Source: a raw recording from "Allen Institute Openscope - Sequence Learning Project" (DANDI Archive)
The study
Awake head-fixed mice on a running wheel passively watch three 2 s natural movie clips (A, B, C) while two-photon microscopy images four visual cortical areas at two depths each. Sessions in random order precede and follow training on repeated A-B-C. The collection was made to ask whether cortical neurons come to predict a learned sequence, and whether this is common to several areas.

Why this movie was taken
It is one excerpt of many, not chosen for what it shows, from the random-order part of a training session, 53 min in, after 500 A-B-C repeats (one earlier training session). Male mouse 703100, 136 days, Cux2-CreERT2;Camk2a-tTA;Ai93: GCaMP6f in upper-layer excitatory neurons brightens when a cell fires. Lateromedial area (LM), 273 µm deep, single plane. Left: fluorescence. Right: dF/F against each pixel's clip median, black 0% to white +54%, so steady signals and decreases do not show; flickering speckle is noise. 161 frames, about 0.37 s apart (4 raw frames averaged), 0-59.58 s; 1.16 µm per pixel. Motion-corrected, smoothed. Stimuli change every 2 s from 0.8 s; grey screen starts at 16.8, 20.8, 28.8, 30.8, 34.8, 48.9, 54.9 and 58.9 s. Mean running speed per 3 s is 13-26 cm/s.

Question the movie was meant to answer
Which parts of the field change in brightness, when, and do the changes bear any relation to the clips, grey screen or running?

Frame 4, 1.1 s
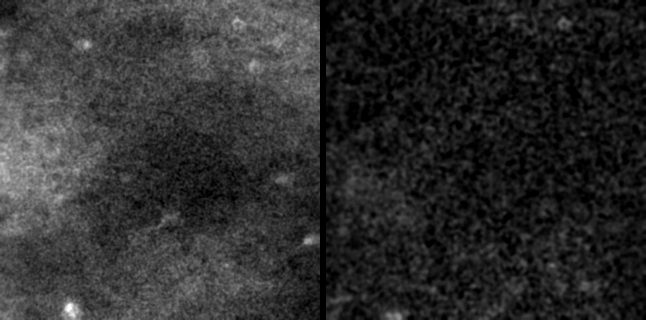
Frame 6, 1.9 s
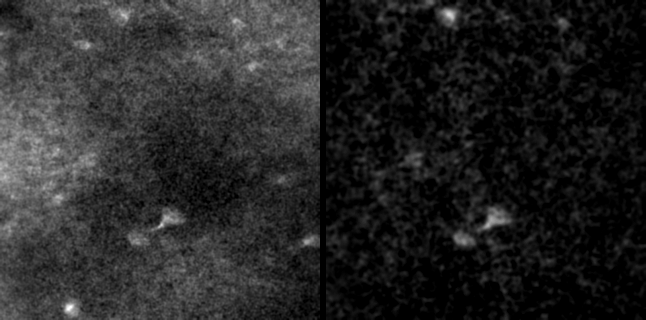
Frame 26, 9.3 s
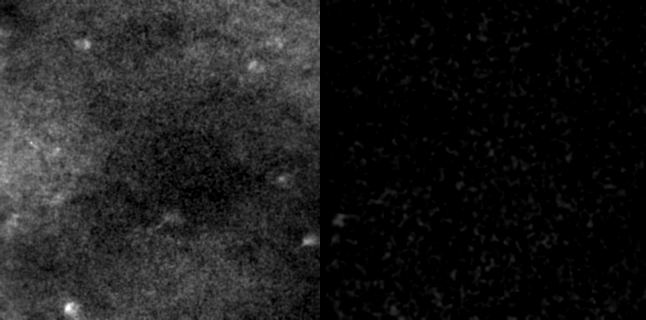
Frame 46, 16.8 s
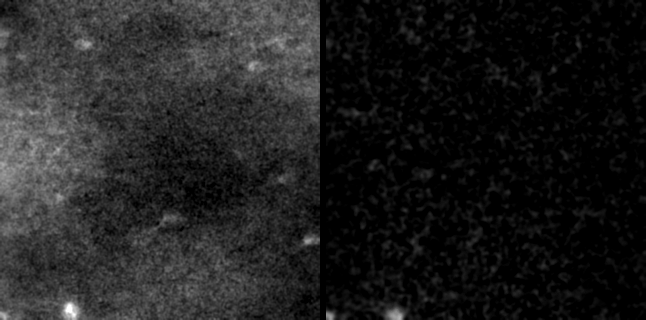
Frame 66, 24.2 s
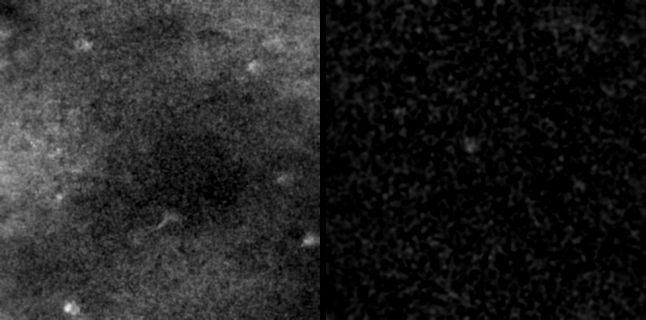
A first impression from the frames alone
Several cells and the neuropil may share one gain for early clip A: strong in the first and last A, absent or weak in the A that follows B. Seen: the top-right cell is strong at 1.5 s and saturated at 57.3 s, weak at 25.3 s, moderate at 37.2 s and silent after the A at 10.8 s. A small soma in the lower right half, which the notes did not match across repeats, appears at the same place at 1.1-1.5 s and 57.3 s. A left-sided body is active near the same place at 1.5 and 57.7 s. The neuropil is also weak after the A at 10.8 s. Inference: response failures may be shared across the population and not private to each cell. The weak A follows four B clips, an order absent from A-B-C training, while the others follow C or grey, so expectation, adaptation and state all fit. With one B-to-A transition these cannot be separated.

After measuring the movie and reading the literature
Three spots share strong and failed clip responses
In one minute of recording, 3 spots in a mouse's visual cortex brightened most on the same two of five showings of a film clip and failed on the one after another clip, but without those 3 the other active spots did not clearly vary together, so shared ups and downs and chance both remain possible.

First, what went against the claim. Shared failure is counted in 3 chosen spots over 5 A clips. When nearby active spots are merged and those 3 are left out, the other 8 responding spots do not significantly co-vary (p = 0.24). No other movie shows a robust repeat (0 of 5). The tests that would settle it, the full random block with pupil and the session before training, cannot be run here.

What is seen is real. A ring-shaped cell at the top right of this LM field fires only during clip A in this minute: 34.5, 1.7, 12.4, 13.9 and 36.2% dF/F. A small soma at lower right and a body on the left also peak at the first and last A and are flat at the second, which follows four B clips. The raw neuropil ranks alike. Summed responses keep the order.

It is not one gain. Of 17 spots with an early A response, 6 prefer the first and last A and 11 do not. Three bodies answer only the first A, two only the last two, and a process at the left fires at the same phase of the first three, including the A where the ring cell fails. Two of the three chosen spots fail at the third A too, which follows C. Neuropil measured from its level before onset is lowest at the third A, where the ring cell answers.

Across 48 automatic spots one shared factor explains more than shuffles allow (p = 0.0025), but merging weakens this to p = 0.041. A quiet stretch around the second A that I first relied on depends on the window and on the A clips (p = 0.05-0.24), so I withdraw it.

Excerpting matters most: one minute holds 5 A clips and one B-to-A step. Averaging four frames and display clipping shave peaks but do not reorder them. The display conversion and a whole-field brightness change of about 5% could touch the neuropil ranking, not the ring cell's.

A weak A after B does not recur consistently: it is absent in LM of the same mouse a week later (2 steps) and in another mouse (5 steps), though one single step elsewhere gave no hits. Expectation is therefore unlikely, and adaptation to repeated B untested.

The nearest known work opened is PMC4534383, on shared gain and offset in V1; PMC5519560 covers coherent neuropil and PMC8397750 variable-gain movie episodes. Nothing general is left as new. I infer some shared variability at about 45% and chance alignment with selection at about 35%; the cause is untested.

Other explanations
1. Independent failures that line up by chance in 5 trials, helped by choosing the cells on those trials: about 35%. For: a check p = 0.24 without the trio, no robust repeat in 5 movies. Against: the best-two-partners test, p = 0.003.
2. Adaptation from four repeated B clips: about 12%. For: neuropil early means fall 1.06, 0.41, -0.49 over the B clips at 4.8-8.8 s. Against: 2 of 3 spots also fail after C. One such transition here.
3. Learned A-B-C expectation weakening A after B: about 4%. Against: grey-to-A is also outside training and gives the ring cell its largest response at A5; no consistent weakening after B in other4 or other2. One transition here.
4. Artefact: about 4%. Shift is at most 0.2 px and no frames repeat; static-texture correlation is flat. Static contrast does vary by about 5% between A2 and A5 and follows the neuropil (r = 0.69), so a small whole-field brightness change could contribute to the neuropil ranking. It cannot make a 1.7 to 36% change in one cell.
5. Neuropil as carrier of the same gain: doubtful. Hits and neuropil give r = 0.91 over 5 A clips here, but 0.19, 0.48, 0.61, -0.47 and 0.39 in the other five. Neuropil also rises when any clip follows grey (A +3.8, B +2.5, C +4.0).
Running does not order the A clips (13, 21, 25, 20, 24 cm/s); running against hits r = -0.32.

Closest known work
Nearest: PMC4534383 (opened, passages): V1 variability is largely shared, with a multiplicative gain and an additive offset. Same: units rise and fall together on repeats of a stimulus. Differs: V1, multi-unit spike counts, many trials. Nothing is left as new beyond a 3-spot, 5-trial example in mouse LM with film clips.
PMC5519560 (opened, passages): neuropil noise correlations are coherent over the field, stronger than cell-to-cell ones, which are near zero. Same: neuropil and cells can co-vary. Differs: V1, gratings.
PMC8397750 (opened, passages): natural-movie responses in V1 L2/3 are sparse, timed episodes of variable gain. Differs: V1, mainly week to week.
PMC10849505 (opened, passages): trained ABCD gratings in V1, mixed support for prediction errors. Differs: no film clips, no random order.
PMC9981605 (abstract only): expectation violation enhances gain in V1, opposite in sign to a weak A after B.
PMC3789212 (abstract only): contrast adaptation in mouse V1.

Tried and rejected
Motion and repeated frames, focus loss, sampling phase and display clipping as causes. A lull around A2 as the explanation: withdrawn, not robust. Population co-variation independent of the chosen spots: not shown after merging (p = 0.24). Retesting the trio a week later in other4: the field aligns at about 7 px shift (r 0.53-0.74), but the three places show no event above 5 MAD, and the recorded plane is 11 um shallower, so it is untested and not absent. A-selective ROIs by rank test: only 1-4 per movie, too few. Simulated one gain with 30% private failures was detected in 97-100% of runs, 70% for other3, but it assumed this clip's wide gain range and unmerged ROI numbers, so a narrower gain could be missed. Rank-1 was tried on several stimulus classes per movie without multiple-test correction; about 6 of 22 fell below 0.05.

